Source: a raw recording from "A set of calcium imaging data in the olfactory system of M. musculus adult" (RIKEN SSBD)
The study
In vivo two-photon GCaMP imaging of the adult mouse olfactory system, from sensory neurons to mitral/tufted (M/T) cells, comparing activity during nasal airflow (natural breathing, artificial sniffing or continuous flow) and during odors at several dilutions.

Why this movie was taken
It is one odor recording of the collection, octylamine 1:100 (dilution inferred from the file name), in a living tracheotomized mouse. GCaMP3 reports calcium in olfactory bulb M/T cells (dendrites in glomeruli, inferred). Artificial sniffing is one cycle per 0.6 s (inferred). Both panels show the same 509 x 509 µm field, 1.99 µm per pixel. Left: fluorescence, lightly smoothed. Right: dF/F against the mean of 48-53 s, 4 µm blur; black no change, red +30%, yellow +80%, white +150% or more, blue -25%, cyan -50%. There are 88 frames, 0.429 s apart (3-frame running mean), from 39.9 to 77.3 s of an 81 s recording. Odor times are not recorded; onset near 55 s is inferred from signal timing in sampled trials of the series; the end is unknown. No motion or bleaching correction; sniffs are not resolved, and fast flicker or banding may be aliasing.

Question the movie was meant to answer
Does calcium fluorescence change around the inferred odor time, and if so where, in which direction and for how long?

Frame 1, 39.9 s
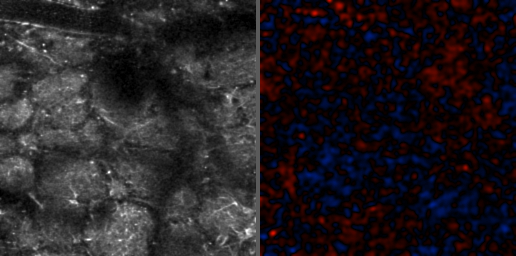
The dendrites of mitral and tufted cells, the olfactory bulb's output neurons, fill the rounded neuropil patches here, each roughly 60-120 µm across and most likely a single glomerulus. In the mouse, each glomerulus collects axons from sensory neurons expressing one odorant receptor, and their glutamate excites the M/T tufts. Periglomerular and short-axon cells, unlabelled here, inhibit both the axon terminals and the tufts. GCaMP3 brightens when spikes and synaptic input raise dendritic calcium, and dims below rest if inhibition or loss of drive silences tonic firing. Brighter threads among the patches are probably individual dendrites, while the dark band with bright edges is probably a blood vessel, since plasma and red cells carry no GCaMP.

Artificial sniffing draws air through the nose about every 0.6 s, so these cells may already be driven by airflow before octylamine, an amine, tests which glomeruli are excited or suppressed.

For now the network is near baseline: the glomeruli show resting fluorescence, and the change map is mostly fine-grained noise. A few broad, weak regions sit slightly above or below their later 48-53 s level. They could be slow ongoing or sniff-driven activity, but aliased sniffing or slight tissue movement could produce them too, and no glomerulus stands out as strongly active.

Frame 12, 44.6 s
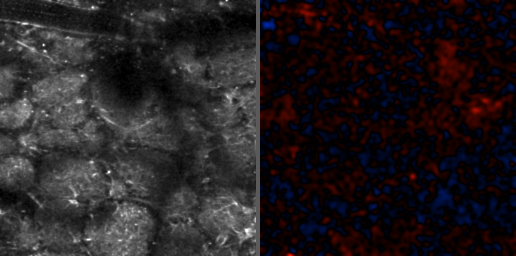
Before the inferred odor, the M/T network is still near rest, but single glomeruli now fluctuate weakly on their own. Dendrites in a small glomerulus at the left edge of the field hold slightly raised GCaMP3 signal from about 40.8 s, strongest near 43.8 s and fading by 44.6 s, well below +30%. The large, bright glomerulus at the lower edge rises faintly around 42.5 s and has largely subsided by 42.9 s.

Because the left-edge rise fills one glomerulus and lasts several sniff cycles, it is more likely shared calcium activity than tissue movement or aliased sniffing. M/T cells of one glomerulus share sensory input and are coupled through their tufts, so they probably brighten together in response to airflow or spontaneous bursts. The shorter rise could still be aliasing.

The broad, weak deficit among the central glomeruli has faded, so it was not lasting suppression. Weak rises at upper right, including a patch with dendrite-like threads, remain ambiguous. These fluctuations set the background that any octylamine response must exceed.

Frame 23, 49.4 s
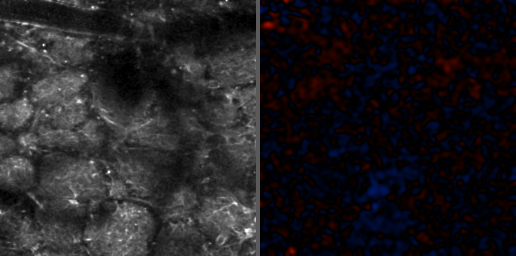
Before any inferred odor, the M/T glomeruli keep fluctuating weakly and at different moments, so each probably follows its own input. Dendrites of the large lower glomerulus brighten together at 45.5 s, settle by 47.6 s, rise again faintly at 48.5 s and dip slightly by 49.4 s. The left-edge glomerulus brightens again around 46.3-46.8 s and is back near rest by 48.5 s. Broader, weak elevation at upper right lasts until 46.8 s, then subsides.

Each glomerulus's rises come about 3 s after its previous one. Known coupling among M/T tufts could make sister cells burst together, but such regularity makes aliased sniff-locked calcium more plausible than I allowed for the left-edge glomerulus. It would still be glomerular activity, with its true rhythm hidden.

The brief bright spot at the lower glomerulus's border near 47.6 s could be one small process or slight movement. The calm after 48 s is partly built in, since these frames enter the reference, and the late dip is too weak to call suppression.

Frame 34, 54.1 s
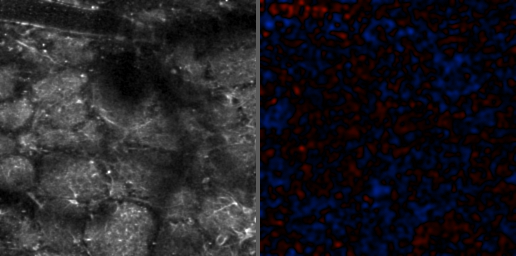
The M/T network is still at rest up to 54.1 s, with no glomerulus showing a sustained change that could count as an octylamine response. The largest local swing is in a small neuropil patch just above the large lower glomerulus: its GCaMP3 signal is slightly low at 49.4 s, brightens briefly at 51.1 s, and is low again by 53.2-54.1 s. A burst in a few dendrites followed by calcium clearance is possible, but aliased sniff-locked calcium or slight focal shift would look much the same.

A glomerulus at the left edge stays faintly below reference from 51.9 to 54.1 s, and the large glomerulus above the lower one rises weakly around 53 s. Opposite, staggered changes fit separate inputs to each glomerulus. The large lower glomerulus keeps its roughly 3 s rhythm, with another faint rise at 51.5 s. Five 0.6 s sniffs span seven frames (3.0 s), so sniff-locked calcium sampled this slowly should repeat at that interval. The left-edge glomerulus follows the rhythm less clearly.

The faint dips at left and upper right could reflect lower tonic drive, but they are too small to call inhibition.

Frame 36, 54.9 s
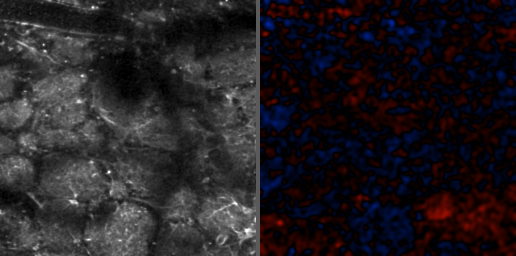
Mitral and tufted cells in one small glomerulus have begun to be excited, probably the first sign of an octylamine response. This glomerulus, just right of the large lower one, sits slightly below reference at 54.5 s. By 54.9 s its GCaMP3 signal fills the neuropil patch, only about +7% but larger than its earlier fluctuations. The neighbouring dendrite-rich glomerulus rises about as much but more patchily, as does neuropil at lower left. The patch-shaped rise without any visible shift of the tissue favours calcium entry over movement. Odor-driven glutamate from receptor axons would depolarize the tufts together.

The running mean blends in the next frame, so the true onset may be slightly later and steeper. All these sites lie in the part of the field probably scanned last, so they may lead only because odor arrived part-way through a scan, rather than because their receptors are more sensitive.

The large lower glomerulus dims faintly at the same time, as inhibition from interneurons could cause, but it has dipped before without odor. The left-edge dip also began earlier. One frame cannot exclude a spontaneous burst; persistence will be the test.

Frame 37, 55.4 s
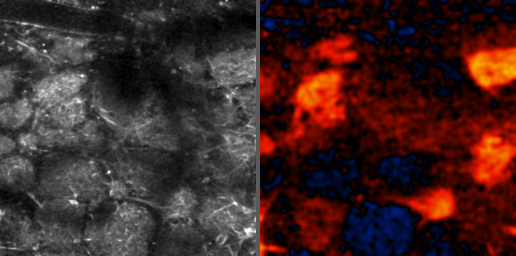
Octylamine has probably reached the receptors, because M/T cells in several separate glomeruli are now excited within one frame step. The small glomerulus beside the large lower one passes +30%, supporting its earlier rise as the start of a response. GCaMP3 signal rises more in a glomerulus at the upper right edge, to roughly +50%, by about +25-40% in an adjoining pair at upper left, a patch at mid-right and a small left-edge glomerulus, and by only about +10% in a broad glomerulus at lower left. These rises fill glomeruli with sharp borders while the tissue stays in place, as expected if receptor axons drive each tuft as a unit. Frame averaging blurs the true onset.

The large lower glomerulus dims more deeply and across its whole outline, with very faint dips in two patches above it. Interneurons recruited by the active glomeruli probably inhibit its tonic firing, though its earlier dips keep this provisional. Faint brightening between glomeruli could be dendrites or out-of-focus light.

The dendrite-rich glomerulus stays weakly raised, at about +8%, so its M/T tufts are probably receiving weak drive too.

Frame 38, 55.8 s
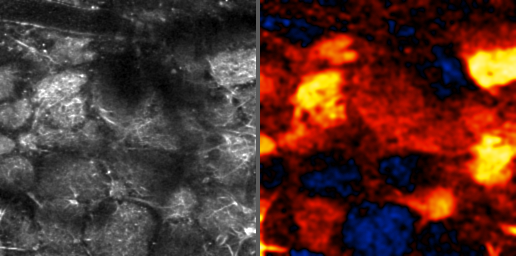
The octylamine response is strengthening, with M/T tufts in the excited glomeruli still accumulating calcium but to different extents. The upper-right glomerulus nearly doubles its change to about +95%, while the larger of the upper-left pair and the mid-right patch reach about +70-80%. The smaller of the pair lags at about +45%, and the small left-edge glomerulus doubles to roughly +60%. The lower-left glomerulus gains only to about +20%. Repeated sniffs probably keep delivering odor, and GCaMP3's slow decay lets successive bursts add up.

The small glomerulus beside the large lower one, the first to rise visibly, climbs only from about +37% to +50%, much less than its neighbours. Local inhibition or receptor adaptation could already be capping it, though unresolved sniff timing could too.

The central neuropil is now clearly elevated, at about +20%, with a fairly sharp lower border. That suggests a weakly driven glomerulus and its dendrites rather than only the out-of-focus light I considered earlier.

The large lower glomerulus and two patches above it stay below rest, which strengthens the case for odor-evoked suppression, by interneurons or lost drive. The new dip beside the upper-right glomerulus is less certain, because resting fluorescence there is low.

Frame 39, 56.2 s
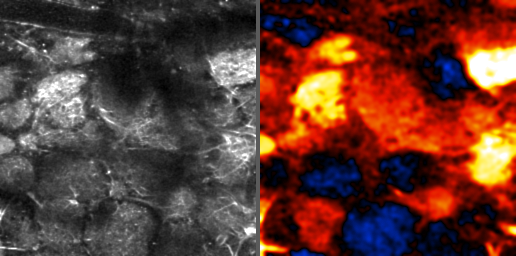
The excited M/T tufts are still gaining calcium, but the glomeruli now diverge in time course as well as strength. GCaMP3 signal reaches at least +150% across most of the upper-right glomerulus, where the map saturates, and exceeds +100% through most of the mid-right patch. The left-edge glomerulus and the larger of the upper-left pair reach about +90%, and the smaller about +70%. A dendrite-rich patch just below the upper-right glomerulus joins at about +45%. Continued receptor input is probably outpacing calcium clearance where the rise continues.

The small glomerulus beside the large lower one is instead declining, from roughly +50% to +40%. Fast-recruited inhibition or receptor adaptation could make it transient, though aliased sniffs remain possible.

The central neuropil climbs to about +35-40% with sharp lower borders. At roughly 200 µm across, it is probably more than the single glomerulus I suggested, perhaps several plus dendrites.

The large lower glomerulus and the patches above it stay below rest while their neighbours rise, consistent with sustained suppression.

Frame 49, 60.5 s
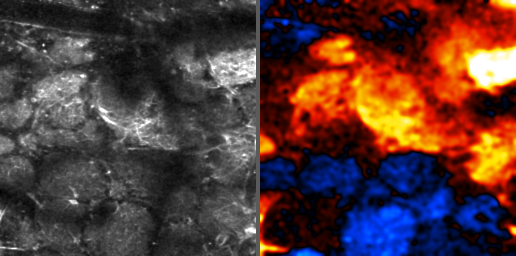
The octylamine response is being reshaped: suppression now dominates the lower glomeruli while excitation persists above. M/T tufts in the small glomerulus beside the large lower one swing from about +40% to just below rest by 57.1 s and sink to nearly -20%. So sustained a reversal makes aliasing unlikely, and receptor adaptation alone would not explain it unless tonic drive were also lost; recruited inhibition is more likely. In awake mice, stronger M/T excitation likewise goes with deeper suppression of other M/T glomeruli (PMC11908152). The large lower glomerulus deepens towards -25%, the dendrite-rich glomerulus at lower right turns to about -8%, and suppression of about -10% fills the patches above with sharp borders. The lower-left glomerulus, after a weak rise, fades to near rest.

Excited glomeruli separate in timing. The upper-left pair and mid-right patch fade after about 57 s, perhaps through adaptation or inhibition, and the dendrite-rich patch below the upper-right glomerulus falls back to about +10%, whereas that glomerulus stays near saturation. The central neuropil climbs slowly to about +65%, probably through weaker or delayed input and recurrent excitation.

The dip beside the upper-right glomerulus was only transient: M/T processes there reach about +50%. Simultaneous opposite changes argue against bleaching or a uniform focal shift.

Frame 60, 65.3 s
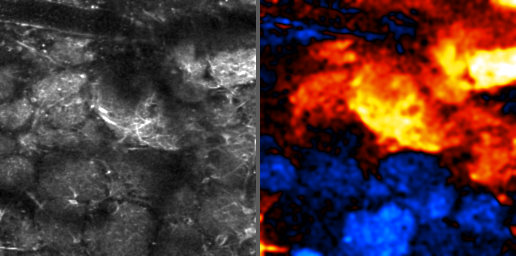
Octylamine excitation is now shifting between glomeruli rather than ending everywhere. M/T tufts in the mid-right patch decline steadily from about +70% to below +40%, and the upper-left pair also weakens. The small left-edge responder drops from roughly +55% to near rest by about 64 s, then slightly below it. Receptor adaptation could weaken drive to these glomeruli; in anesthetized mice it explains most glomerular habituation to a long odor pulse (PMC4585128). Inhibition probably helps the last one reverse.

The central neuropil stays strong and creeps up to about +75%, over +100% in its brightest parts, while processes beside the upper-right glomerulus climb to about +75%. The dendrite-rich patch below that glomerulus recovers to about +30%. Slower receptor input or recurrent excitation could sustain these late responses. The upper-right glomerulus itself begins to leave saturation at its edges. Such opposite trends argue against simple odor removal, though slow focal drift could contribute to the smaller ones.

Suppression holds near -25% in the large lower glomerulus and weakly reaches lower-left neuropil that was near rest. Lasting about 8 s, it looks more like continuing inhibition or lost tonic drive than a brief pause after a burst.

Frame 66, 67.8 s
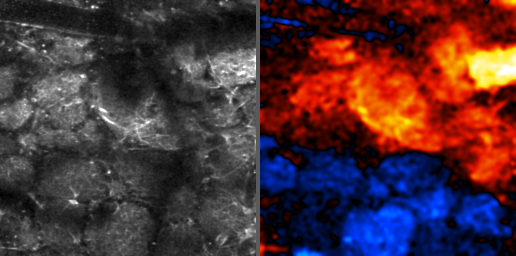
The sustained late excitation is now breaking down, probably because its drive has suddenly weakened. M/T tufts and dendrites in the central neuropil gain slightly until about 66.5 s, averaging just over +80%, then fall to roughly +50% by 67.8 s, much faster than they rose. The processes beside the upper-right glomerulus drop alongside them, and that glomerulus loses more of its saturated area while staying above +100%. Falling together within about a second suggests that shared input is ending and calcium is being cleared, with GCaMP3 decay smoothing the drop. Another octylamine trial in this field falls at the same time, which favours a timed event such as odor removal over a spontaneous collapse of recurrent excitation or adaptation alone.

The upper-left pair and mid-right patch barely join this fall, so the response has not ended everywhere. Neuropil around the small left-edge responder and below the upper-left pair moves from near rest to faintly above it, perhaps as inhibition eases. The lower glomeruli remain suppressed, so any such release is local so far.

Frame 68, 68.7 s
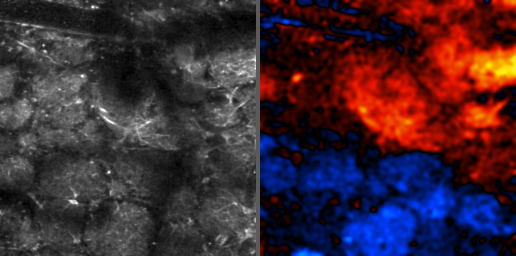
The octylamine excitation is now collapsing across most responding glomeruli, as expected if odor input has largely ended and M/T dendrites are clearing calcium. The upper-left pair, at about +30% at 67.8 s, falls below +10% by 68.7 s, and the mid-right patch drops from about +35% to +10%. These two therefore joined the fall later rather than being spared. The upper-right glomerulus loses its saturated core and sinks from about +110% to +60%, while the central neuropil eases to about +30%. A fall this widespread favours lost shared drive over adaptation in single glomeruli.

The dendrite-rich patch below the upper-right glomerulus instead rises, from about +37% to +44%, perhaps through lingering input, release from inhibition or an odor-off response. A spot about 15 µm wide beside the upper-left pair brightens to about +50%. A spot lights up at the same place in another octylamine trial, so it is more likely a cell body or process than movement. Transient odor-off calcium rises are known in mouse juxtaglomerular neurons (PMC3578271).

Neuropil below that pair slips back to about rest, which weakens my suggestion of easing inhibition there. The large lower glomerulus stays near -20%, so suppression is outlasting much of the excitation.

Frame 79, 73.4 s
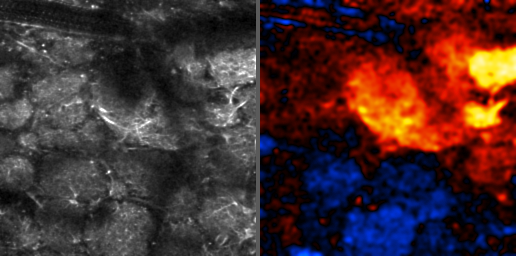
The M/T network is not simply returning to rest: a second wave of excitation builds in selected glomeruli while suppression eases. GCaMP3 signal in the central neuropil recovers from about +30% to +45-50%, mostly by 70.4 s, then levels off. The dendrite-rich patch below the upper-right glomerulus doubles from about +45% to +85%, passing +100% along its brightest dendrites, and the upper-right glomerulus climbs again from about +60% to +95%. The mid-right patch first falls almost to rest by about 69-70 s, then recovers only to about +20%, while the upper-left pair stays near rest. The small bright spot beside that pair peaks near 69 s and fades by 71 s.

Because several strong early responders stay near rest, odor input may well have ended, with rebound firing, recurrent excitation or odor-off responses driving the regrowth. In mice, some M/T cells fire specifically to a drop in odor concentration (PMC6397952). Odor lingering in the nose is another possibility. Another octylamine trial shows the same selective regrowth, so it is not a chance burst.

The lower-right dendrite-rich glomerulus returns nearly to rest and the patches above the large lower one partly recover, probably as inhibition wanes or tonic drive returns. The large lower glomerulus remains near -15%. Slow focal drift may add to these small recoveries, but hardly explains the strong, localized rises.

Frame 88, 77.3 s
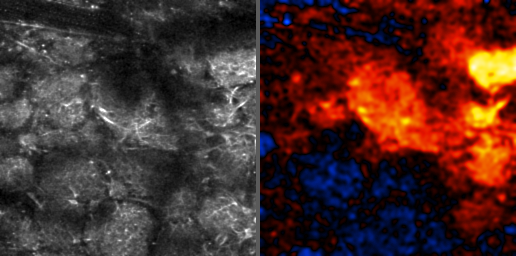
Excitation is moving again within the M/T network while suppression lifts. Tufts in the mid-right patch, an early responder that had faded, climb steadily from about +20% to nearly +50% by 76.9 s, then level off. Fine processes beside it brighten around dark, rounded spaces, perhaps unlabelled cell bodies. Meanwhile the central neuropil eases to about +40% and the dendrite-rich patch below the upper-right glomerulus slips to about +75%, while that glomerulus stays strong near +90%. One glomerulus left of the central neuropil also rises, to about +25%.

The small glomerulus beside the large lower one returns to rest, the lower-right dendrite-rich glomerulus reaches about +10%, and the large lower glomerulus recovers to about -5%. Waning inhibition or returning tonic drive would explain this. Release from inhibition, rebound or renewed receptor input could revive the mid-right patch; the tissue shifts by less than 1 µm, too little to explain so large a rise, and another octylamine trial shows the same revival. Over 20 s after the inferred onset, the network has not returned to baseline.

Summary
Each olfactory bulb glomerulus pools axons from sensory neurons with one receptor type. Their glutamate excites M/T tufts, while interneurons inhibit them. GCaMP3 shows the balance as dendritic calcium above or below its resting level.

From 39.9 to 54.1 s, the glomeruli fluctuated only weakly, partly in a roughly 3 s rhythm that fits aliased sniffing. One small glomerulus rose at 54.9 s, perhaps first only because of scan order, and several separate ones by 55.4 s. By 56.2 s the upper-right glomerulus reached +150% in most of its area, while the large lower glomerulus dimmed. The small glomerulus then reversed to below rest by 57.1 s, and suppression spread through the lower glomeruli. The upper-left pair and mid-right patch faded slowly, while the central neuropil climbed until about 66.5 s. Most excitation fell between 67 and 69 s, but selected regions rose again from about 69-70 s as suppression eased. At 77.3 s the network was still away from baseline. Odor probably started the response and its removal probably caused the fall; inhibition, adaptation, recurrent excitation and rebound may have shaped it.

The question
Yes, calcium signal changes near the inferred odor time, in both directions. Compared with the quiet 54.1 s frame, 56.2 s shows strong rises in the upper-right, upper-left, mid-right and left-edge glomeruli, and dimming in the large lower one. The frames at 60.5 and 67.8 s show sustained excitation above and suppression below. Duration varies: about 2 s of excitation in the small glomerulus that reverses first, over 20 s in the upper-right glomerulus and central neuropil, and about 20 s of suppression in the large lower one, deepest near -25% and close to rest by the end.

The movie answers where and in which direction clearly, but how long only partly, because odor times are unknown and the recording stops before full recovery. A second octylamine trial in the same field repeats the sites, directions and times of the main changes, so they are probably tied to the stimulus. Without a clean-air trial, an effect of switching airflow cannot be excluded.

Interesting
1. Two strongly excited glomeruli switch sign: the small one beside the large lower glomerulus by 57.1 s, and the left-edge responder more slowly, by about 65 s. Recruited inhibition may overtake excitation at different speeds. The reversals are clear and repeat in the second trial; the cause is not known. Imaging receptor axons alongside M/T cells, then blocking GABA receptors, would separate inhibition from lost input.

2. The dendrite-rich patch below the upper-right glomerulus rises to about +45% at 56.2 s, falls to about +10%, then climbs to about +85% after the collapse near 68 s; the mid-right patch revives by 76.9 s. Both repeat in the second trial. This could be an odor-off response, known in mouse juxtaglomerular neurons (PMC3578271), or rebound or renewed input. I am confident of the rises, but not of their link to odor offset. Varying odor duration with recorded valve times would test it.

3. By 67.8 s suppressed glomeruli form a nearly continuous lower territory beside the excited one, in both trials. Interneurons could spread inhibition locally, or neighbours could share tuning. The pattern is clear here; its generality to other odors and fields is uncertain. Other odors, motion correction and silencing of short-axon cells would test it.

